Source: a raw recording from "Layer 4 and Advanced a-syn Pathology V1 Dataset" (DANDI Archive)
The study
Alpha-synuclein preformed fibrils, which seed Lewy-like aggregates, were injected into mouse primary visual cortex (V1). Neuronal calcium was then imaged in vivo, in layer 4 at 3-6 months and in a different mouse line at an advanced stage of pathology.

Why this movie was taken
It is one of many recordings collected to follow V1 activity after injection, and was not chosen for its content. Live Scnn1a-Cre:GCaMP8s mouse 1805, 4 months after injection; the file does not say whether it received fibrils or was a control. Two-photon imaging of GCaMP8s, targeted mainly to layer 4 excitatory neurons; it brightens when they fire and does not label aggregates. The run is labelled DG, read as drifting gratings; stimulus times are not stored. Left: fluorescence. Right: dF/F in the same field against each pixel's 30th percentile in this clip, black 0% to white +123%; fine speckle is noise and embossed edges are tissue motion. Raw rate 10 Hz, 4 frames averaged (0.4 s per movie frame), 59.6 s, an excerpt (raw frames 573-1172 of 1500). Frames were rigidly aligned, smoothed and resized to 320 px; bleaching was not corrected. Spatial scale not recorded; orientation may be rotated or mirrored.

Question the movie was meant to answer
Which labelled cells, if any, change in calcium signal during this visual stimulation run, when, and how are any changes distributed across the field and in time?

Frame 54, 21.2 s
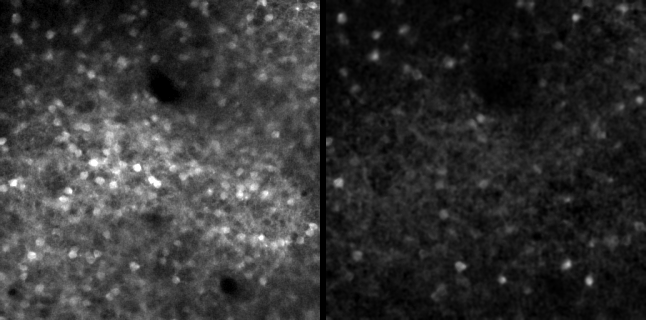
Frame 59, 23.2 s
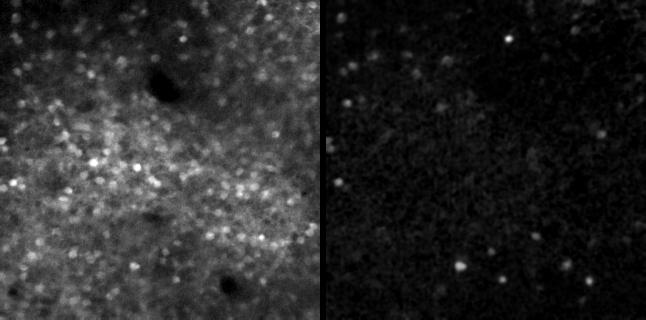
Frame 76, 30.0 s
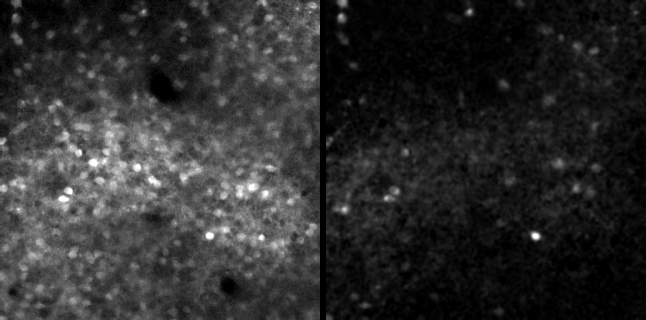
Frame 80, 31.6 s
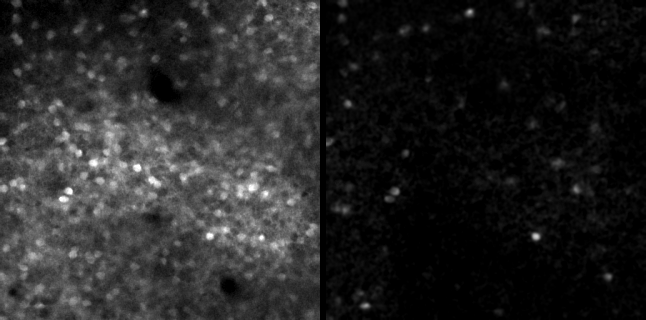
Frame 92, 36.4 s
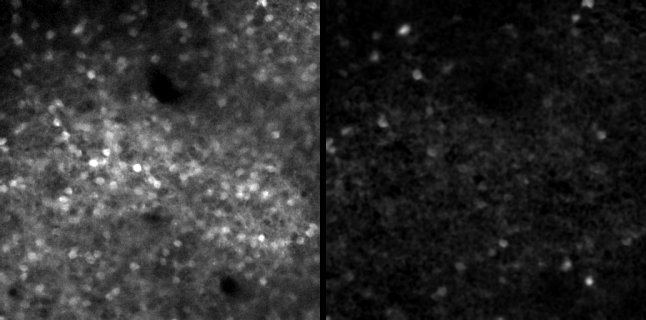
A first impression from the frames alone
A second ensemble beyond the band recurs with largely separate timing. Several somata beyond the band, including a large irregular one and three closer to the smaller vessel, are active at 20.4-23.6 s and again, at the same positions, from about 35.6 to 41.2 s. A marginal soma at band level is bright at 22.0 s and again at 38.8-41.2 s. The first ensemble's isolated band soma and band-edge soma are not prominent in these frames. Inference: two interleaved ensembles, perhaps preferring different orientations, would turn the apparent random turnover into alternation. Orientation tuning in mouse V1 is known to be intermixed, which could explain the scatter, but a coarser bias toward one side of the band is also possible.

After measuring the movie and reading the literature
A cell group recurs, among several groups
In one minute of mouse visual cortex activity, part of a scattered group of cells active at about 22 s is active together again at about 38 s (9 of 21 cells, against 26 of 154 others), but it is one of at least four groups taking turns, not half of a two-group alternation.

What cannot be tested comes first. Stimulus times and behaviour are not stored, and none of five other movies showed the same cells. Cause is therefore inferred.

The reported recurrence is there. Five somata matching the description, plus one I added, rise at 20-24 s and again at 36-41 s: 6 of 6, though chosen by eye. An unbiased version is weaker but holds. Of 21 cells picked from the first bout alone, 9 are active in the second, against 26 of 154 other active cells (p=0.0002). Without the six core cells it is 5 of 16 against 26 of 153 (p=0.004). The two windows are more alike than 99% of comparable window pairs. Twelve of the 21 do not return by this criterion, so membership is only partly stable.

Two alternating ensembles is too simple. Independent halves of the cells agree on four activity patterns, and on six but not five; a stricter variance test supports three. I claim at least four. In a six-part fit the two named groups hold 50 of 175 cells. One first-group marker, (16,16), stays bright in the first bout. The 15 shared cells are not closer together than chance (196 vs 174 px, p=0.87), so a bias to one side is not supported.

Focus drift is the most serious artefact. Against my reading, background texture outside the cells recurs with activity in all six movies, vessel edges move slightly, quiet somata vary more in the bouts, and one core cell has no visible soma at rest. Yet quiet somata deviate as much at 46 s as in the bouts (8.9 vs 10.1 and 9.8), while the core deviates 34 vs 154 and 125. Drift may be present but does not explain the core well. Averaging and baseline choice do not create the result; the excerpt limits it to one minute (a check for baseline).

The likely cause is intermixed neurons answering gratings, with behavioural state as a close rival. No trial rhythm was established. Recurring patterns exceed shuffles in four of four other grating movies after global regression, three of four without, and not clearly in the one spontaneous movie. One ordered repeat, 8-24 s to 24-40 s, appeared in one of six movies and does not survive correction.

The nearest paper opened, PMC8376248, already shows recurring ensembles in mouse V1, and intermixed tuning is known. Nothing general is left as new. The record does not report this, and no source paper was found.

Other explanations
1. Internal or behavioural-state ensembles: about 30%. For: core mean follows the global signal at r=0.58; such groups are published for V1. Against: global regression changes core r only from 0.69 to 0.65. No behaviour is recorded.
2. Axial drift as main cause: about 8%; minor drift likely present and not excluded. For: residual texture outside masked cells recurs with the population pattern (rho 0.86, and 0.66-0.91 in all other movies); vessel edges shift by about 0.1-2 px; quiet somata spread more in bouts (IQR 0.94-1.18 vs 0.96-1.05 at 27-32 s) and their changes correlate between bouts (0.51 vs 0.34-0.37 with 46 s); (242,264) has no soma contrast at rest. Against: quiet somata deviate as much at 46 s as in the bouts (8.9 vs 10.1 and 9.8) while the core deviates 34 vs 154 and 125; quiet median contrast is 1.04 and 1.03 in the bouts but 0.83 in the known motion event. Quiet cells were chosen for low variation, and vessel floors are clipped by display contrast.
3. One global signal: about 3%, insufficient by regression and by negative correlation with the first group.
4. Chance overlap of slow traces in a chosen window pair: about 4% (shift null p=0.0005; held-out and window-pair tests).
5. Strict two-group alternation (a description, not a cause): not supported, because at least four groups reproduce.

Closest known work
PMC8376248 (opened, passages), nearest: co-active ensembles in mouse V1 during spontaneous activity and gratings, recurring over weeks, tested with circular shifts; seqNMF sequences in a supplement. Same: recurring co-active groups. Differs: layer 2/3, one orientation at known times, no fibril study. Left as new: nothing general, only a single clip from a layer-4-targeted line.
PMC4974656 (opened, passages): V1 tuning is intermixed with weak clustering (about 40 um); explains scatter, does not study ensemble timing.
PMC10781645 (opened, passages): ordered slow sequences in entorhinal cortex, not found in visual cortex of running mice; no gratings.
PMC4338011 (opened, passages): spontaneous pair correlations in V1 related to tuning.
PMC8643497 (opened, passages): fibril-seeded mice, whisking-linked correlations raised in somatosensory cortex.
PMC11785254 (opened, passages): hyperexcitability after fibrils; no V1 ensembles seen in the passages.
PMC11015011 (abstract only): cells activated or inactivated together by visual stimuli.

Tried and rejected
- Same-cell test in other movies: fields do not match.
- 4 s trial rhythm: spectral peak, not significant. A state-change peak at 8.7 s was not tested against noise.
- Spatial clustering: 1 of 6 NMF groups closer than chance, p=0.009 uncorrected, not the reported group (p=0.63).
- Texture similarity as a drift test: cannot separate drift from signals in neurites.
- Thresholded vessel area: confounded by surround brightness.
- My earlier wording of five or six groups, and of no random set in 5000 matching under every neuropil correction, was too strong: four groups, and p=0.0008 with full subtraction.
- Processing: this is the 40% of the run in the clip (600 of 1500 raw frames), so recurrence outside it is unknown. Averaging four raw frames hides order within 0.4 s but cannot create bouts of several seconds. A baseline from the same clip changes cell counts, not the result. Rigid alignment leaves axial and local motion. Single-plane imaging can mix depths.
- Fibril effect: injection status unknown, no claim.

